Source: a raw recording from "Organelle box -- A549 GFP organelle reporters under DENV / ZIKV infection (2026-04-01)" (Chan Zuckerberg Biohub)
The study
Live A549 human lung adenocarcinoma cells, each well carrying one GFP-tagged organelle marker, were imaged in 3D every 6 hours under uninfected, Dengue virus or Zika virus conditions, with two replicate wells of each according to the archive's general description.

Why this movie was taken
It is one of 16 Zika virus fields with this marker (wells B5 and B6; this one is B6), in a collection that also has Dengue and uninfected fields for comparison. It was not chosen for what it shows and may be uneventful. Left: GFP-tagged TOMM20, marking the mitochondrial outer membrane, as a maximum projection that may not span the whole cell depth (gamma 0.7; the brightest parts can saturate). Right: the same field in label-free phase, one plane, reconstructed from brightfield. Both panels are grey; 0.352 µm per pixel. There are only 4 frames, at 0, 6, 12 and 18 h after the first; filming began a few hours after virus was added, and no dose is given. No channel reports which cells are infected. Cells can move, divide or detach unseen between frames. Contrast is fixed; bleaching, drift and focus are uncorrected. Fields of one well may overlap and are not independent replicates.

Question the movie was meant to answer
Do the TOMM20 signal, its arrangement in cells, or the cells' appearance in phase change over 18 h in a Zika-exposed well, and if so, how?

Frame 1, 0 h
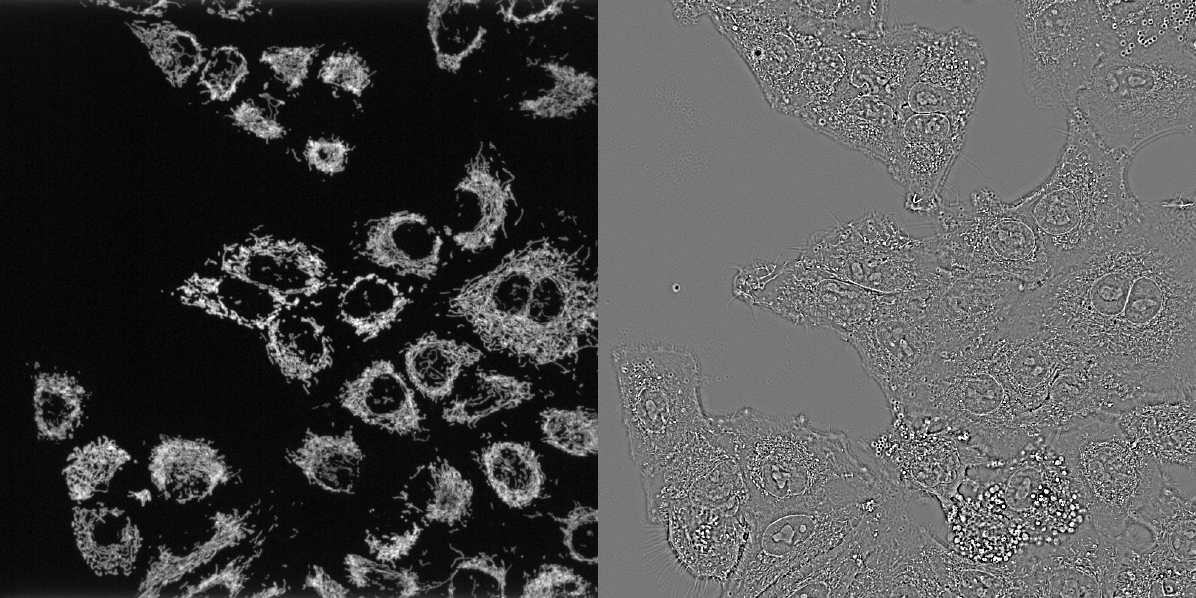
These A549 cells are lung epithelial cells that spread as flat, cohering islands, and their mitochondria form a network that fusion and fission constantly remodel and that is carried along microtubules. TOMM20 is a receptor of the outer-membrane import complex, so its GFP tag outlines each mitochondrion whether or not it is respiring well. Zika virus replicates on rearranged ER membranes, which contact mitochondria. In other work, flaviviruses have been reported to shift mitochondria toward either elongation or fragmentation (Zika fragments them in neural stem cells by 24 h, PMC7785723), and dengue protease cuts the mitofusins that drive fusion, one of which supports antiviral signalling (PMC4696832). The experiment asks whether such remodelling, or cell damage, appears over 18 h.

A few hours after virus addition, most cells look well spread and attached, with nucleoli visible in phase. In about two thirds of them mitochondria nearly encircle the nucleus, while several cells of the upper island already gather them on one side. Mitochondrial shape is mixed too: many cells hold fine filaments, whereas a group at the island's free edge carries thicker mitochondria (about 1.0 µm across as displayed, against 0.8 µm in a large cell that appears to have two nuclei pressed together). In the lower-left corner one cell is domed, held by radiating retraction fibres, with a coarse, granular centre instead of clear nucleoli, so it is probably rounding up for division. Two neighbouring cells in the lower island are packed with refractile vesicles or droplets, which may reflect stress or lipid storage. None of this identifies infection, since early variation and culture stress could look the same.

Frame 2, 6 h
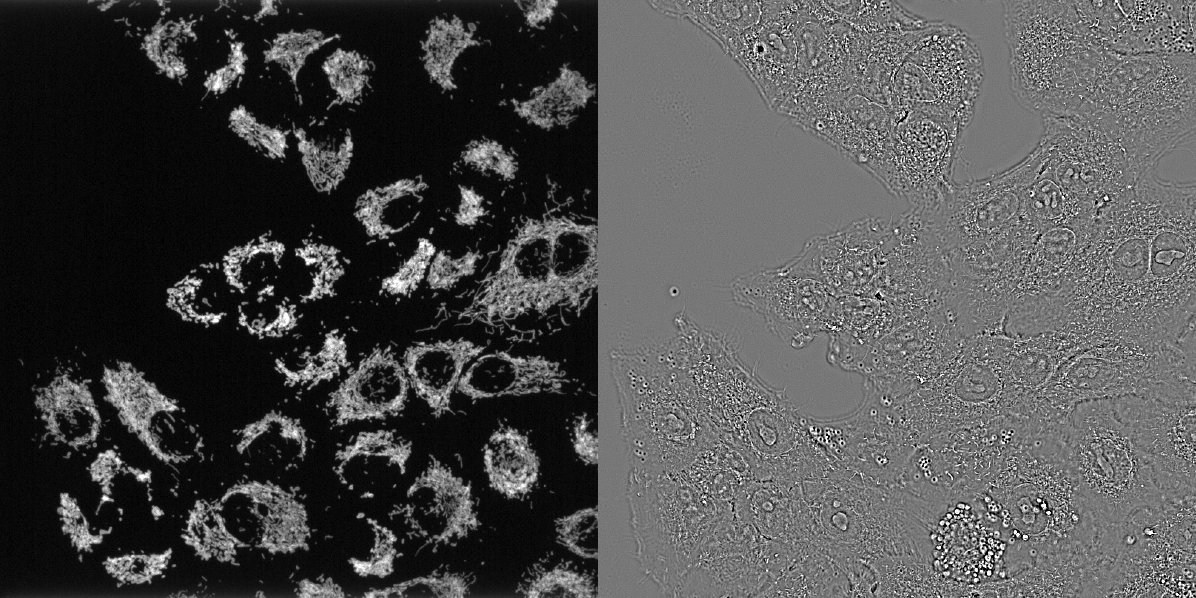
Over these six hours, many cells shift their mitochondria to one side of the nucleus, and the cells probably divide as well. Mitochondria nearly encircle the nucleus in about 30% of cells, against about two thirds at 0 h; open arcs or caps are now commonest. Next to the upper gap, where one large arc lay beside one nucleus at 0 h, two small caps lie beside two nuclei, and together they hold about 90% of the arc's TOMM20 signal, as expected if a division shared them out. In the lower-left corner the domed cell is gone, and two flat cells there hold caps facing away from each other, plausibly its daughters. No mitosis was caught. At the free edge the mitochondria remain short and thick, while other cells, including the apparently binucleate one, keep long filaments that reach outward, so there is no general collapse into fragments.

Division can itself produce such caps: in other human cells, mitochondria are carried away from the division plane toward the daughters' periphery as mitosis ends (PMC4538849). Polarised migration is an alternative. In other A549 work, Zika replication vesicles also come to cluster on one side of the nucleus (PMC13288479), but nothing here marks them. Most cells stay spread and attached, without widespread rounding. Of the two droplet-laden neighbours, one stays packed in a tight cluster while the other now holds only a few droplets, so storage is falling or material has been shed in that cell.

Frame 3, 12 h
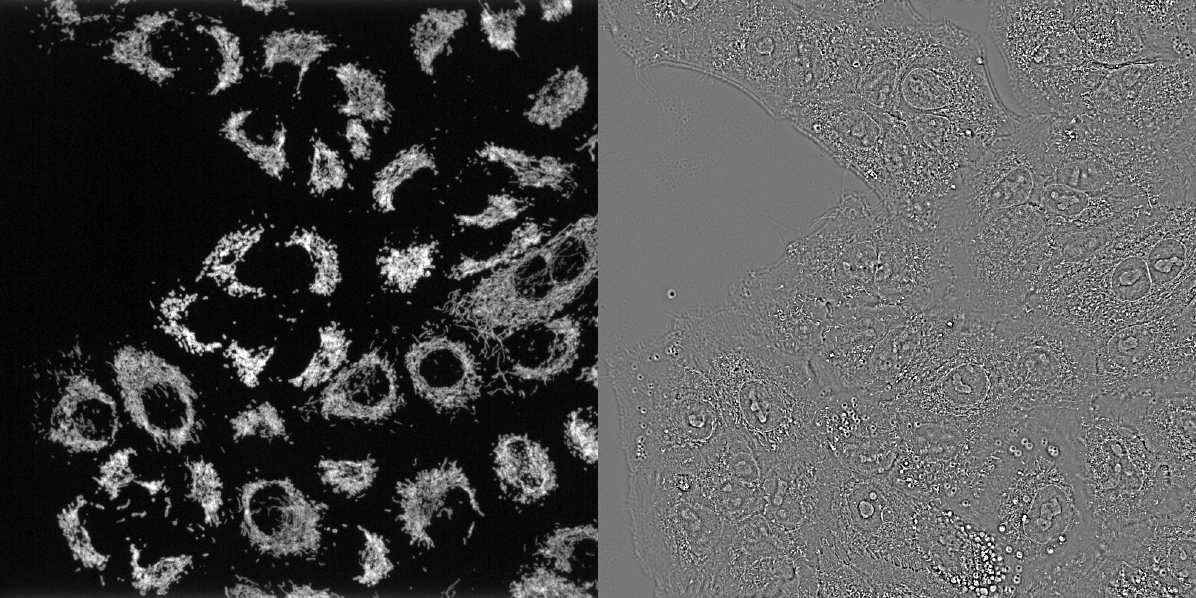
The islands close their gaps, while the split in mitochondrial shape persists between cells. The notch between the free-edge group and the lower island fills with flat, attached cells, and cell-free ground falls from about 21% to 14% of the field, so spreading continues. In the free-edge group the mitochondria are short rods and granules about 1.1 µm across, gathered in caps that face outward; they were already short and thick earlier, and filaments elsewhere have not broken up, so this is a lasting difference between cells more than a new wave of fission. A neighbour holds a compact granular patch.

The centre that these caps surround is not empty: phase shows two nuclei pressed together inside the upper pair of caps, and further nuclei inside the lower ones. The nuclei themselves therefore account for most of the cleared space. Caps on the far sides of touching nuclei are what recent sister cells, or neighbours sharing one polarity, would show. The lower-left group has the same design.

The caps are not a one-way change: one lower-island cell with a lopsided network at 6 h now encircles its nucleus more fully, and the apparently binucleate cell keeps long filaments. Across the field, though, rings are no commoner than at 6 h. Cell-to-cell differences in infection could explain the split in shape, but so could its presence at 0 h. Droplets now lie along one side of the packed lower-island cell and are scattered nearby, and widespread rounding is still absent.

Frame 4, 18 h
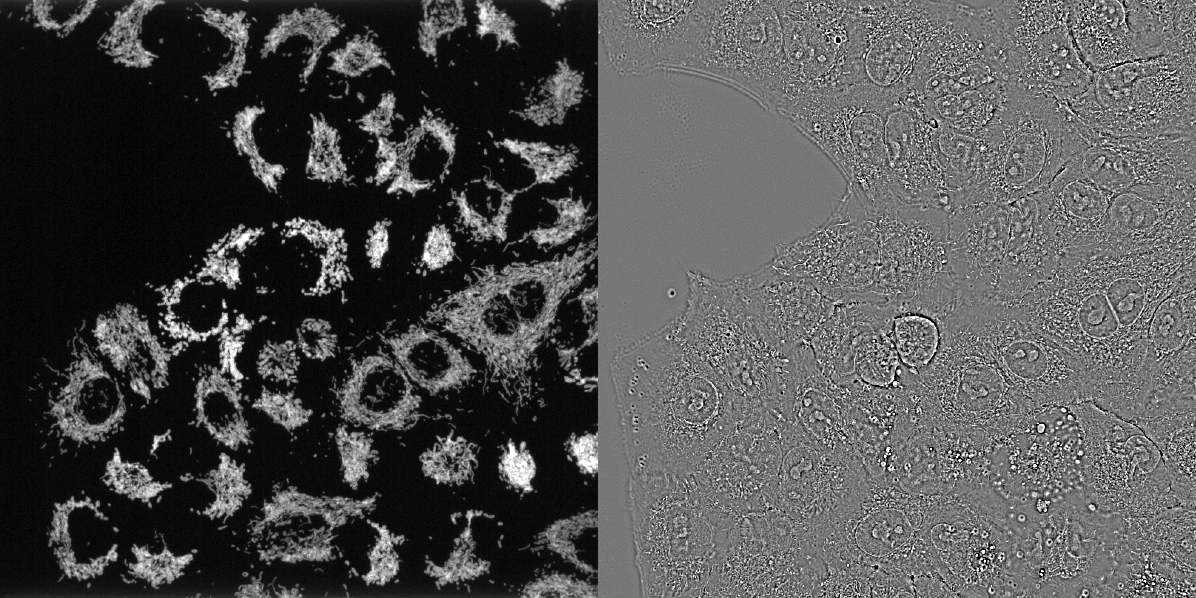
Two cells have probably completed or are completing division, while the split in mitochondrial shape persists. Below the free-edge group, phase shows a sharply rounded cell beside a neighbour, each with a small, radial TOMM20 cluster, in the area where a single cap lay at 12 h. This fits daughters that have yet to respread, though early detachment could also round a cell; their dim signal may only mean that tall cells rise out of the projected depth. Where one compact granular patch sat at 12 h, two patches now flank a pair of nuclei and together hold about the same TOMM20 signal as the one did, so its mitochondria were probably partitioned between daughters. No mitosis was caught.

The free-edge group keeps its short, thick mitochondria in arcs outside its paired nuclei. The apparently binucleate cell and two ring-bearing neighbours retain filaments. At the lower right, a compact, very bright mass lies beside one nucleus where an open network surrounded it at 12 h: about half the area, about 60% brighter, with roughly 80% of the total signal. That fits mitochondria gathering into a smaller, thicker volume, if it is the same cell. A bright patch at the field's edge beside it was already bright at 12 h and is now brighter. Refractile droplets now fill a cell just above the earlier cluster, its mitochondria loosely curled, suggesting stress or lipid storage.

In this interval, remodelling is cell-specific, without widespread fragmentation or death; infection remains unidentified.

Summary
TOMM20 outlines mitochondria whose shape depends on fusion and fission and whose position depends largely on microtubule transport. At 0 h these A549 cells already differ: many hold fine filaments, while the free-edge group carries shorter, thicker mitochondria. Mitochondria nearly encircle the nucleus in about two thirds of cells at 0 h, but in only about 30% at 6 h and 25% at 12 h, with a partial return (about 37%) at 18 h. The islands spread and close their gaps, mostly by 12 h, as cell-free ground falls from about 27% to 13% of the field, so the cells still adhere and migrate. They probably also divide: a domed cell at 0 h gives way to two flat ones, one arc is replaced by two caps at 6 h, and at 18 h two patches hold the TOMM20 signal of the one before, while a rounded cell and its neighbour hold small radial clusters. No mitosis was caught. At 18 h one lower-right cell's mitochondria form a compact, very bright mass where an open network lay at 12 h. Refractile droplets persist in a few cells, and most cells remain attached.

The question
Partly. Arrangement changes: caps replace many rings between 0 and 6 h, and short, thick mitochondria persist beside filamentous ones throughout, with no general fragmentation. Total TOMM20 signal rises by about 30%, mostly because cells cover more of the field; brightness within cells rises only about 10%, and a few cells become compact and bright. In phase, the islands merge, droplets shift or appear in other cells, and one cell rounds, without widespread detachment.

None of this can be assigned to Zika virus. Two uninfected fields of the same collection also show caps from 0 h, thick and filamentous mitochondria side by side, spreading and rising cover; one has droplet-laden cells and a rounded pair with small clusters. Total TOMM20 signal rises in both, by about 16% and 57%, although in-cell brightness falls in the first and stays flat in the second. Infection is unmarked, filming began after exposure, and these are few fields. In A549 cells, other work finds Zika and West Nile replication vesicles clustering on one side of the nucleus, with mitochondria gathered there by 30 h in West Nile infection (PMC13288479). A late, one-sided mass like the lower-right one is the feature worth testing, not the early caps.

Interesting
1. Mitochondrial caps face outward around shared centres that hold nuclei, in the free-edge and lower-left groups, from 6 to 18 h. Touching nuclei with caps on their far sides suggest recent sisters, since mitochondria move toward the daughters' periphery as mitosis ends in other human cells (PMC4538849); shared polarity or a multinucleate cell could also do it. Membrane, centrosome and nuclear labels, imaged every few minutes, would separate these.

2. The apparently binucleate cell keeps its paired nuclei and fine, extended filaments for 18 h. Failed cytokinesis could produce the pairing, and size or ploidy might favour an extended network. I am fairly confident of the pairing, not of the link. Membrane staining, DNA content and network length across many such cells would test it.

3. Refractile droplets crowd two neighbouring cells at 0 h but only one at 6 h, spread to its side at 12 h, and fill a cell just above at 18 h. Lipid storage, vacuolation or transfer of debris are possible; cell identity is uncertain, and droplet-laden cells occur without virus. Neutral-lipid and lysosome dyes, viral RNA staining and faster imaging would distinguish them.

